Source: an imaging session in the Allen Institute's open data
# VGLUT3-lineage cells in motor cortex: a shared wave around licking, and one cell that pauses

A mouse was offered water for raising the activity of one neuron in its motor cortex. That neuron turned out to have little activity of its own. It rose and fell with about half of the labelled cells recorded around it, in slow waves that were present before the task began. During the task these waves began before licking and peaked during it. When the mouse let the spout arrive without licking, the wave was missing, although the same cells still answered the starting tone within about 50 milliseconds.

A few cells broke from the group as the tongue reached the spout. Three bursting cells shut off, a fourth switched on, and one normally active cell fell to its floor for about a second. One genetic label thus covered cells that treat the start of an action in opposite ways.

## The cells and the task

The cells were labelled through Slc17a8, the gene for the vesicular glutamate transporter VGLUT3. In cortex and hippocampus, this transporter is best known from inhibitory basket cells that contain cholecystokinin (CCK). In hippocampus these cells release glutamate along with GABA, though inhibition normally dominates (Pelkey et al., 2020, eLife). The label also marks some other cells, including ones that probably used the gene only during development. The cells here may well be interneurons, but nothing in this session confirms it.

Twenty-five cells, chosen by the experimenter, were imaged 150 micrometres deep in primary motor cortex of a four-month-old male, at 58 frames per second. They carried the calcium indicator XCaMP-G. Activity is given as ΔF/F, the percentage by which a cell exceeds its current resting brightness, and changes in it as percentage points.

After 104 seconds without a task came 45 minutes of training. Each trial opened with a tone. The brightness of one "conditioned cell", above a fixed level, then set the speed at which a spout travelled 7 millimetres toward the mouth. If the spout arrived within 10 seconds, a lick within the next 2 seconds released water. The spout withdrew 0.8 seconds before the next tone, usually only once the conditioned cell had fallen quiet. Of 237 trials, 200 were rewarded and 12 timed out. On the other 25, called ignored trials, the spout arrived but the mouse did not lick in time. The activity needed for a given spout speed was raised about fivefold, in seven steps. The animal's earlier training is not known from this session.

## The conditioned cell belongs to a ready-made ensemble

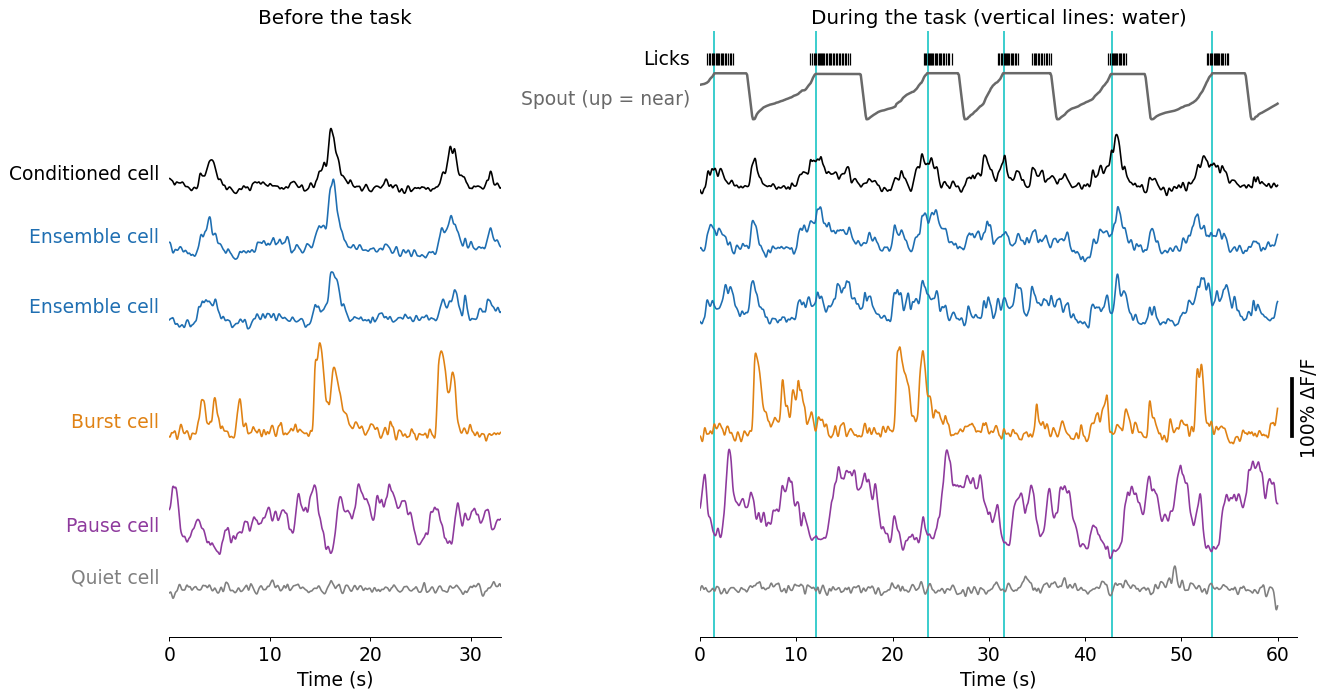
The traces show the conditioned cell, two of its partners, and examples of the other patterns described below. Eleven cells followed the conditioned cell with correlations above 0.55, measured over half-second intervals. I call these twelve the ensemble. Its border is soft, since several more cells followed it weakly. The median correlation was 0.61 within the ensemble and 0.33 across all pairs, and a single shared pattern carried 42% of the variation among the 25 cells.

This session's training did not build the group. In the short period beforehand, the same twelve cells were correlated at 0.73 and produced nine spontaneous waves. Those waves typically peaked at 44% ΔF/F, almost the same as the 45% of waves on rewarded trials. Relations among the cells measured in those 104 seconds were enough to predict 74% of the conditioned cell's variance during the task from the other cells alone.

Nor were the cells merely responding to the same task events. With the effects of tone, spout, licks and water removed, their correlation was still 0.55. They shared the particular size and timing of each wave.

Optical explanations fit poorly. Frame-to-frame noise was nearly independent between cells, so none was recorded twice. The correlation remained 0.61 at moments when the brain was not displaced sideways. Three quiet cells showed no wave, which argues against a glow over the whole field, although local light from neighbouring fibres could still inflate the correlations.

The probable cause is common input, from nearby pyramidal cells or from pathways that signal arousal and movement. In visual cortex, the Sncg class of interneurons, which includes putative CCK cells, is more active during running (Bugeon et al., 2022, Nature). The spontaneous waves here may likewise mark fidgets or surges of arousal, but neither body movement nor pupil size was available to test this.

## The wave leads licking and does not need water

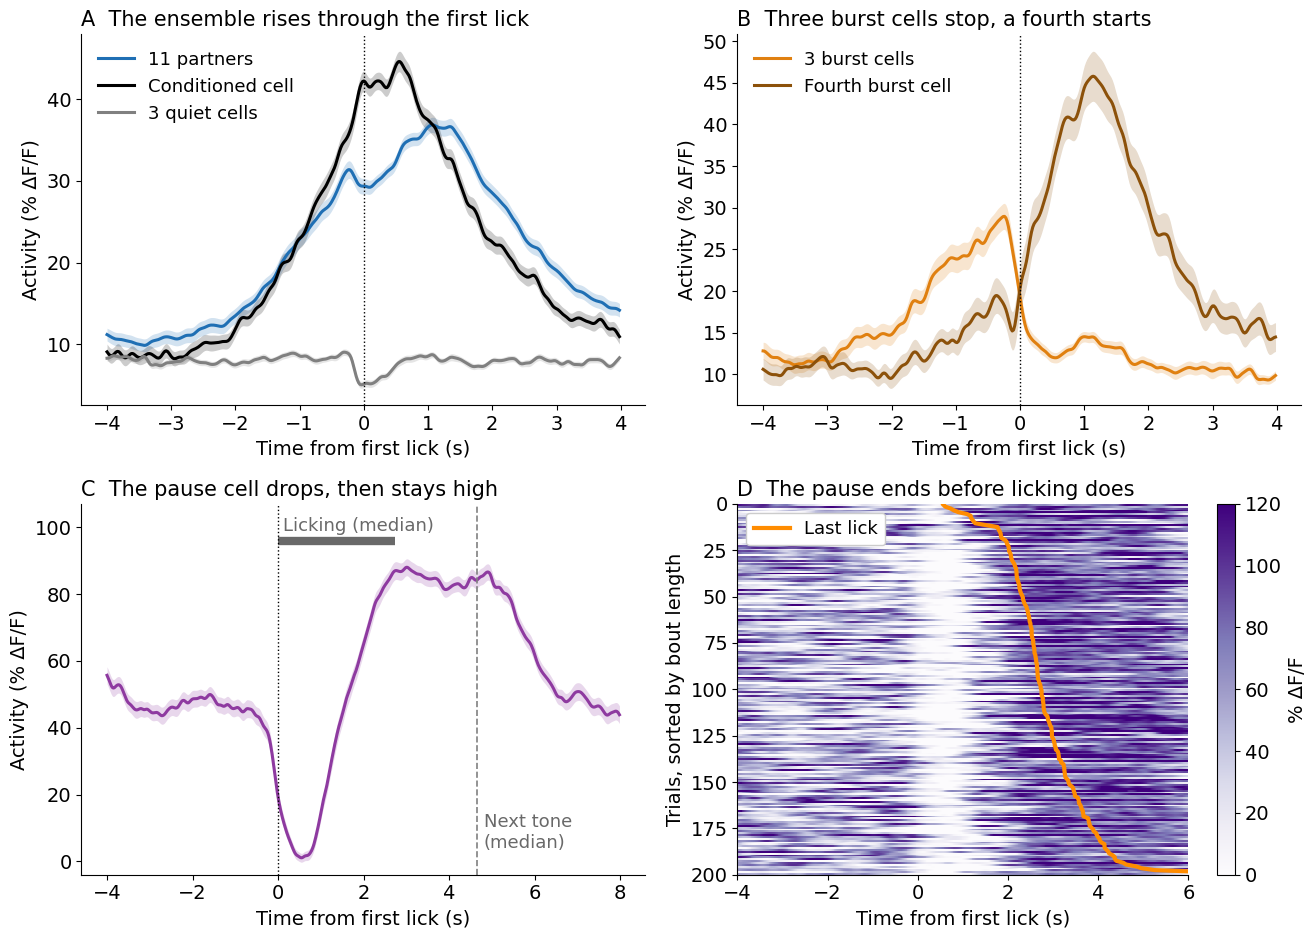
Panels A to C average the 200 rewarded trials, with shading for standard errors. Twenty of the 25 cells were more active in the second before the first lick than three seconds earlier, beyond what randomly shifted timing produced. The ensemble began to climb about 2 seconds before the lick. It went from 10% ΔF/F to 31% at tongue contact and peaked at 37% about a second later. The conditioned cell peaked about half a second after contact, when the spout had usually arrived and further activity earned nothing.

Part of this lead is built into the task, because activity brings the spout and the mouse cannot touch it until it is near. Eleven unrewarded bouts of licking at a stationary spout avoid that circle. The ensemble rose on all eleven, and on average reached nearly 50% ΔF/F. However, it began only about 0.6 seconds before contact, when the mouse may already have been moving.

The wave therefore needs neither water nor a moving spout, and it looks more like a companion of action than a report of reward. Its longer lead during trials could reflect anticipation, movements that precede tongue contact, or simply the closed loop.

## Three cells burst during the approach, and a fourth takes over

Four cells were quiet most of the time and produced large, brief bursts. Three favoured the spout's approach. The most active of them exceeded 50% ΔF/F in the two seconds before the first lick on 62% of rewarded trials, against 20% in an equal period shortly afterwards. The other two did so on 33% and 24% of trials before the lick, and on about 8% or fewer after it.

Their average activity built up alongside the ensemble, peaked 0.24 seconds before contact, and then collapsed from about 29% to 13% within half a second (panel B). The collapse was sharper when timed from the first lick than from the spout's arrival or the water. Because calcium signals lag, whatever stopped these cells acted before the tongue touched anything. The fourth cell did the reverse, bursting on 26% of trials before the first lick and 58% after it.

The three early cells are not a necessary prelude to licking. At least one of them burst before the lick on 137 of 200 rewarded trials, but before only one of the eleven unrewarded bouts. They also burst during the spontaneous waves, and spent two to four times as large a share of time strongly active before the task as during it. My guess is that they follow a movement, such as a postural or forelimb adjustment, that ends when the mouse commits to licking.

## One cell pauses as licking starts, then stays high

One cell behaved unlike any other. It was active most of the time, and its most reliable signal was a pause. Its total brightness fell by 31% around the first lick, with a decline on 184 of 200 rewarded trials. The fall was steepest about 0.1 seconds before contact and took the cell from roughly 47% ΔF/F to near zero. Two to three and a half seconds after the water, it was 25% brighter than before the pause, and it stayed high until the next tone (panel C). This need not be a rebound: when the spout withdrew with no recent licking, the cell also rose, from 29% to 65% ΔF/F.

The pause marked the start of licking and did not last through it (panel D). The cell regained its earlier level a median of 1.5 seconds after the first lick, while the tongue was still working at about six licks per second. It recovered before the last lick on about nine trials in ten. An extra second of licking postponed recovery by only 0.13 seconds, whereas an extra second of waiting for water postponed it by about half a second. Water was not essential, though: unrewarded bouts brought a weaker and less consistent dip, of 18%, and a similar later rise.

A cell can seem to go dark by moving out of focus, and the brain did shift by a few micrometres during licking. The quiet cells dipped by about 3 points at the first lick, which may be such an artefact, and six more cells, four of them in the ensemble, dipped briefly by 3 to 15. But the pause cell's drop was more than ten times that of the quiet cells and was just as deep when no sideways shift was detected. Movement in depth is harder to exclude.

In hippocampus, CCK basket cells are quiet during locomotion and active at rest, alternating with parvalbumin basket cells (Dudok et al., 2021, Neuron). The pause cell resembles them only in part, since it was far less active on trials without licking (35% ΔF/F) than just after drinking (over 80%). If it is inhibitory, it would briefly release its targets as an action begins and then restrain them more strongly. It was no simple mirror of the ensemble, since their correlation over the whole task was only −0.04. The near-simultaneous fall of other cells hints at a shared inhibitory input at movement onset. This reading rests on one cell, and most of its labelled neighbours were active during its pause.

## The tone still gets through when the mouse stops responding

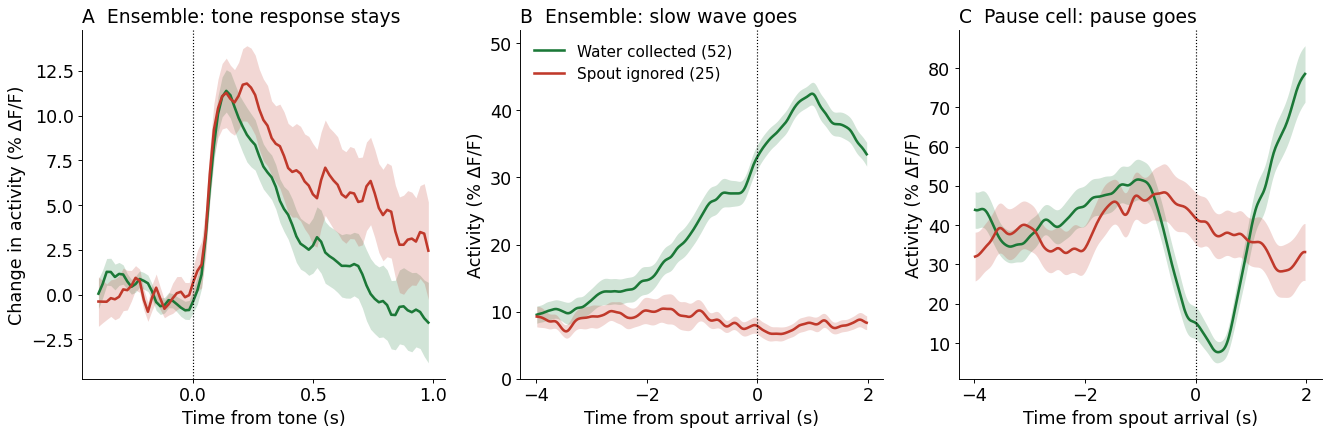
The starting tone evoked a second, much faster kind of activity. The ensemble began to respond at about 50 milliseconds, peaked near 130 milliseconds at about 12 points, and had fallen halfway back by 0.4 seconds. Twenty-three of the 25 cells responded, although the smallest responses, of 2 to 3 points, could be background light. The ensemble rose on 213 of 236 tones and did not habituate. The spout's withdrawal just beforehand evoked no such fast response in the ensemble.

Late in the session the mouse began to let the spout arrive without licking. The figure compares those 25 trials with 52 rewarded trials from the same part of the session. A wave exceeding 25% ΔF/F accompanied arrival on 51 of the 52 rewarded trials and on only one of the 25 ignored ones. The pause cell did not pause at the ignored arrivals either. An approaching spout alone drove neither pattern. On six ignored trials the mouse licked 2 to 5 seconds after arrival, too late for water, and each time a full wave came with the licking.

The tone response was untouched. Averaged over its first 0.3 seconds, it was 9.5 points on ignored trials and 8.4 on rewarded ones, a difference well within chance. It was 12 points on the 14 ignored trials with no lick for ten seconds on either side of the tone.

These cells therefore seem to receive two separable drives: a fast one that follows the sound regardless of engagement, and a slow one tied to what the animal does. The fast drive could come from an alerting pathway, such as cholinergic or thalamic input, or from a small startle movement. The session cannot tell these apart.

The previous trial left at most a weak trace. The tone response was 8.8 points after a rewarded trial and 12.5 after an unrewarded one (p = 0.008). The difference became marginal once the fading tail of the previous wave was allowed for. Neither wave size nor trial duration carried over much from one trial to the next (correlations of −0.13 and 0.14).

## The wave moved later without singling out the conditioned cell

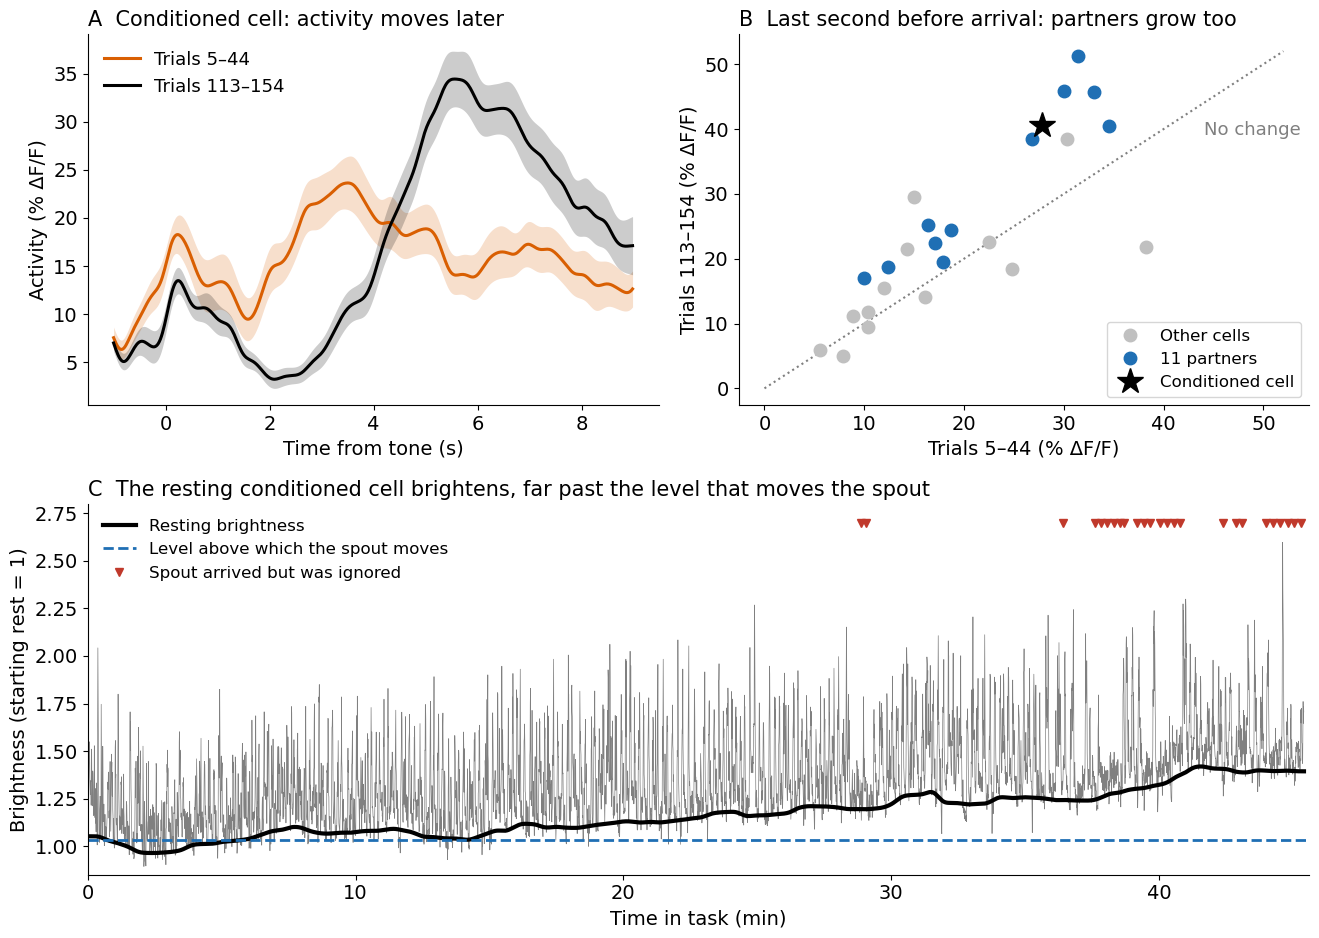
Between trials 5–44 and trials 113–154, the task became 1.8 times as demanding. Even so, arrivals rose from 35 of 40 to 42 of 42, and the median trial stayed just under 6 seconds. The conditioned cell's activity in the last second before arrival grew from 28% to 41% ΔF/F. On its own, that looks like the learning usually seen in this task.

But all eleven partners grew as well, on average from 23% to 32% (panel B). The conditioned cell gained somewhat more than their average in absolute terms, yet in proportional growth it ranked sixth of the twelve (second if slow changes in resting brightness are not discounted). Its activity over the whole trial cycle barely changed, from 17.3% to 17.8%.

What changed was timing (panel A). Between one and three seconds after the tone, when activity would have sped the spout along, the conditioned cell fell from 15% to 5%, and every partner fell too. The wave's typical onset moved from 2.5 to 4.6 seconds after the tone. By then the spout was 3.4 millimetres from its destination, compared with 5.0 earlier. Whether elapsed time or the spout's nearness triggered it is unresolved. Practice, difficulty and water intake all increased together, so the shift need not be learning.

In broader layer 2/3 populations, learning in this task is sparse, and the conditioned neuron gains more than most of its neighbours (Daie et al., 2026, bioRxiv preprint). Here the whole ensemble shifted together. One possible reason is that strong common input leaves little room to adjust one member. Another is that the mouse never needed to, as the last finding suggests.

## A slow brightening took over the work

The conditioned cell's resting brightness rose by 39% between the first and last five minutes (panel C). This was the largest rise of any cell. The median change was 2%, and the others ranged from −27% to +29%. The level at which the spout began to move stayed fixed, and from the start measurement noise crossed it often enough to make the spout creep. The resting cell thus supplied about a third of the drive in the first 40 trials and three-quarters in the last 40. Despite the harder settings, the spout's speed while the ensemble was quiet rose from 0.54 to 0.76 millimetres per second, past the 0.7 needed to arrive in time.

Replaying the recorded activity through the task's rule reproduced the outcome of 233 of the 237 trials. For the final 83 trials, the replay gave 79 arrivals with the brightening and only 11 without it. Without it, 24 of the 25 ignored arrivals would not have happened. Even the perfect run in trials 113–154 may have depended on it. Of those 42 arrivals, 35 survived subtracting the brightening, but only about a quarter survived if it also magnified the waves, as an optical change would. A real mouse might of course have worked harder without this help.

The brightening could be a learned rise in steady firing, but an optical cause seems more likely. It persisted while the mouse ignored the task, the cell's largest waves grew in proportion, other cells drifted in both directions, and the image slid about 8 micrometres over the session. Against the simplest optical account, the cells' sensitivity to brief sideways shifts did not predict which ones brightened. Drift in depth and a slow change in resting calcium both remain possible.

Either way, the brightening offers an explanation for the later wave. As the spout increasingly came by itself, the mouse may have learned to keep still and act only when it was close.

## What this suggests about the circuit

In this one mouse, most of the sampled VGLUT3-lineage cells shared a fast response to sound and a slow wave around action, and the slow wave was what changed over the session and with engagement. A minority marked the switch from approach to licking by turning off. If these cells are inhibitory, the group would not simply apply or lift a brake during movement. Inhibition from the ensemble would build before licking and peak during it, while the targets of a few other cells would be released just as it starts. Testing that idea requires knowing which cell types these are and whom they contact.

